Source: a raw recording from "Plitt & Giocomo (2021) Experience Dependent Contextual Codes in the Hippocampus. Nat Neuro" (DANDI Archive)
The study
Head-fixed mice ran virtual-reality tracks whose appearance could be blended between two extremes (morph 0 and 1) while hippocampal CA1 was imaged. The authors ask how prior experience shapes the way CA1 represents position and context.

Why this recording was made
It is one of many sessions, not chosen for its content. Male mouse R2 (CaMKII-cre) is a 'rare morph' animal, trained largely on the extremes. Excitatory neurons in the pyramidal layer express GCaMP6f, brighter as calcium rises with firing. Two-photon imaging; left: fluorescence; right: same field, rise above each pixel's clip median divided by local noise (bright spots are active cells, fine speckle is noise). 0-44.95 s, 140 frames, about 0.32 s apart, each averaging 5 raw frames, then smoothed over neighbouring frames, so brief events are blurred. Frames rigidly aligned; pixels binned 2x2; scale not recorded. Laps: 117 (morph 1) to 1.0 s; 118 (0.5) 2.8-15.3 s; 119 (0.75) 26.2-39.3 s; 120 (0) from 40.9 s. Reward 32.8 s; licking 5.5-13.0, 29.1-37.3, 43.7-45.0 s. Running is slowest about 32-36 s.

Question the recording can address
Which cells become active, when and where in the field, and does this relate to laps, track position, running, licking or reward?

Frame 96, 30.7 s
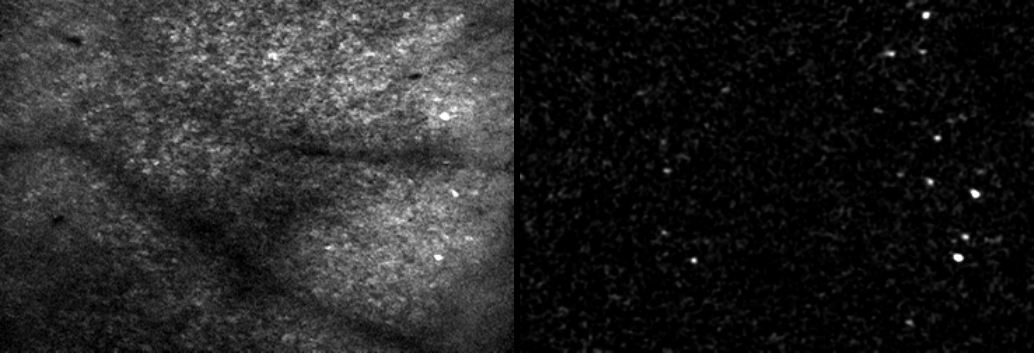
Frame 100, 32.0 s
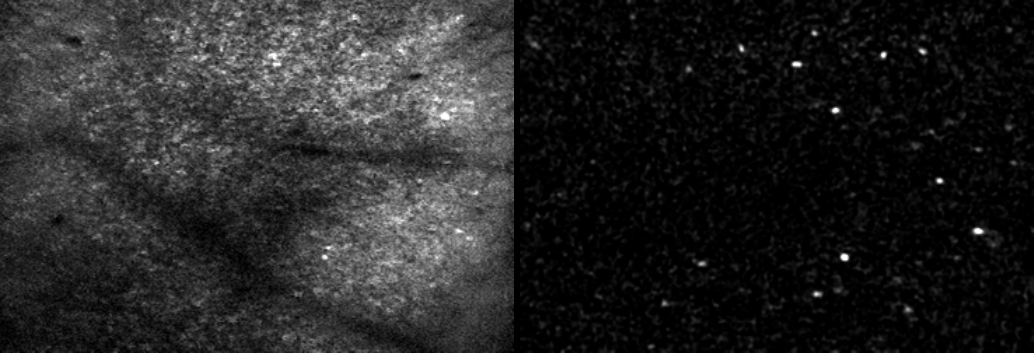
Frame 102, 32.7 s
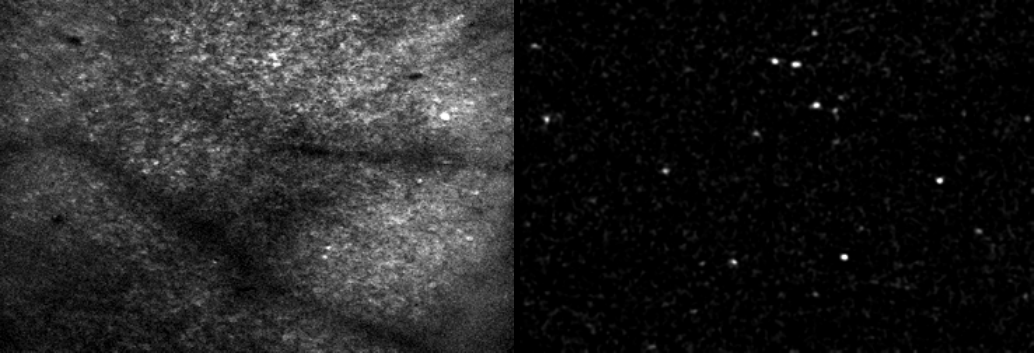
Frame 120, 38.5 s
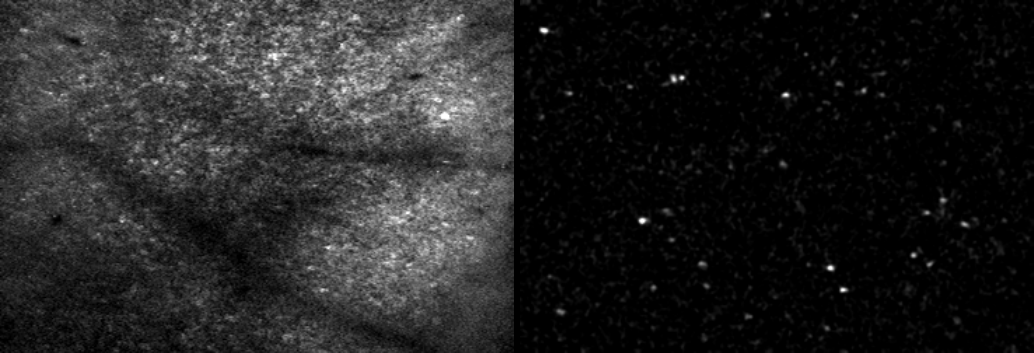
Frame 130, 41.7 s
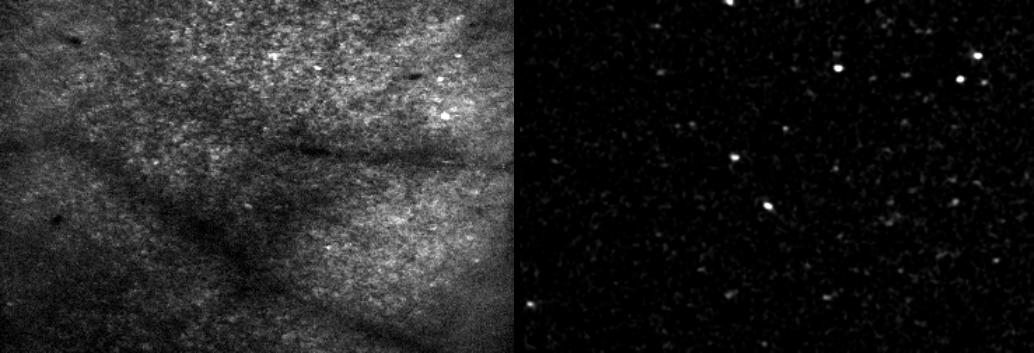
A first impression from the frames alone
Silence after reward spans the whole field, with weak background grain. Seen: a scattered set is active at 33.3-33.6 s, then no cell stands out from 34.6 to 35.9 s, with the tissue still sharp. The right panel's background grain is also fainter at 35.9 s than in many other frames. A single strong cell by the oblique shadow leads recovery by 36.5 s, before licking stops. In the slow unrewarded phase at 11.3-12.6 s, with licking, two cells stayed strong. Inference: near stillness and consumption may suppress sustained firing and also lower diffuse neuropil calcium. The weaker grain could instead reflect a small axial shift or display processing.

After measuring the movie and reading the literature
Memory-area cells fall quiet after a rewarded stop
In one clip, nearly all detectable hippocampal cells went dark together for about a second and a half, roughly two seconds after a mouse reached its reward; the lull is real, but it followed only one of seven rewards this completely, its cause is untested, and lower activity at rest is already known.

The claim that survives is narrow: one lull, in one mouse. It followed 1 of 7 rewards this completely, and of nine slow 2-s bins across the movies only three fell to half the usual activity or less, all in mouse R2. Tests that would show its cause (many stops, place maps, unsmoothed traces, field potentials) could not be run.

The lull itself is clear. Cells in CA1 kept lighting up for over a second after the reward at 32.8 s. Detection in the fluorescence panel then falls from 13-18 spots per frame to 0, 2, 1, 1 and 0 at 34.6-35.9 s, with over 20 again by 38.2 s. Only 1-2 of 339 ROIs are active per frame, across all quadrants, and new events nearly stop. Pasted full-size transients are found as readily in lull frames (694 of 744) as in others (642 of 704), though weak events are missed in both. The image matches its median unusually well and landmarks hold. Averaging could hide brief bursts, but could not erase sustained transients for 1.6 s.

The claimed weak grain is not special. Grain is typical, and the small brightness dip is equally present in the vessel shadow. A neuropil effect is not supported. Two cells did stand out at 11.3-12.6 s, but about ten others were active and the mouse was moving.

The best reading is loss of running-driven firing, about 60% likely and for mouse R2 only. In its second session the three deepest minima all occur at 3-9 cm/s, one about 7 s after a reward, and activity rises with speed in both sessions. That support is modest: the shift test gives p of about 0.05 each, its floor. Several measurements disagree. R2 was normally active in three other slow bins, including one at zero speed. R1, F3, F2 and R4 show no positive relation to speed, and F3's deepest dip came during running. The independent-cell surrogate, which none of 2,000 runs beat here, also gives low p at minima unrelated to stops in R1 and F2. It therefore shows that cells vary together, not why. What sets this lull apart is depth: 0.06 of median, against 0.30 at the lowest in the other movies.

The nearest opened paper, PMC11501041, already reports higher pyramidal calcium activity in locomotion than rest; PMC13400744 shows reduced but persistent place firing when stopped. Rest-active CCK cells are a candidate mechanism from a review, untested here. The source paper could not be opened. What is left as new is an unusually complete example.

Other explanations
1. Active suppression tied to reward or consumption, about 0.12. For: 1-2 s after reward, near-complete, licking goes on. Against: 1 of 7 rewards; licking from 29.1 s did not suppress; R1 and F2 show no drop after reward; partial dips occur without fresh reward. 
2. Place sampling: parked at about 325 cm, few cells have fields there, about 0.15. For: position 325-324 cm at 34-36 s; recovery on moving off. Against: in-field firing is reduced but persists in immobility elsewhere. Needs place maps; not run. 
3. Chance gap, about 0.08. The surrogate test treats cells as independent, but they share track and behaviour. The same test also gives low p at other minima: R1 0.004 at 14.6 s in steady slow running, F2 0 of 2,000 at the clip's start, rec_15970463 0.0115; F3 0.093. So a low p shows co-fluctuation, not a stop effect. Depth is unusual: 0.06 of median against 0.30 or more for the deepest in the five other movies. 
4. Focus, brightness or display artefact, about 0.03: fine structure, landmarks, left-panel detection and equal sensitivity speak against it; no z-stack to test axial shift directly. 
5. Neuropil calcium drop: about 0.02; the vessel shadow dips as much.

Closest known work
NEAREST: PMC11501041 (passages opened): two-photon CA1 imaging in head-fixed mice, pyramidal cells more active in locomotion than rest (11 fields, 6 mice). Same: less calcium activity at rest. Differs: dark belt, no reward, averages. Left as new: one near-complete, 1.6 s lull after a rewarded stop, as a single example. 
PMC13400744 (passages opened): CA1 probe recordings; in-field firing 12.9 Hz running, 3.8 Hz immobile, lower in quiet than active immobility. Differs: electrophysiology, imposed stops, place coding persists. 
PMC12229891 (passages opened): CA1 imaging, roughly 6 s stationary period after reward excluded from analysis. Differs: silence not quantified in passages read. 
PMC11554531 (review passages opened): cites Dudok et al. 2021 for CCK basket cells active at rest and suppressing pyramidal cells; original PMC7979482 not openable. 
PMC7906988 (passages opened): excludes pauses under 2 cm/s. PMC12229899 (passage opened): reward-relative sequences; no silence in passage.

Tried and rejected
Rejected: lateral motion and display, sensitivity loss, special neuropil or grain drop, reward as general trigger (1 of 7), speed as general predictor (only R2). Focus shift unlikely but not tested by z-stack. 
Could not run: unsmoothed traces, place maps, many stops, field potentials, pupil or face, brake-imposed stops without reward. 
RAW-DATA PROCESSING: averaging 5 raw frames and 1-2-1 smoothing blur events and can hide bursts well under 0.3 s (such as ripple-linked firing), so sparse spikes in the lull are possible; they cannot create a 1.6 s gap in sustained transients. The per-pixel clip median defines baseline, so steadily active cells would not count. A single plane of bright cells is seen. The 45 s excerpt is one selected stop; its frequency in the session is unknown. 
Other caveats: listed speed and position disagree at 32-34 s (1 cm/s against a 20 cm advance), so stop time is uncertain; behaviour in 2-s bins; F2 counts (115 per frame) may saturate detection; F3 has few cells (median 5).

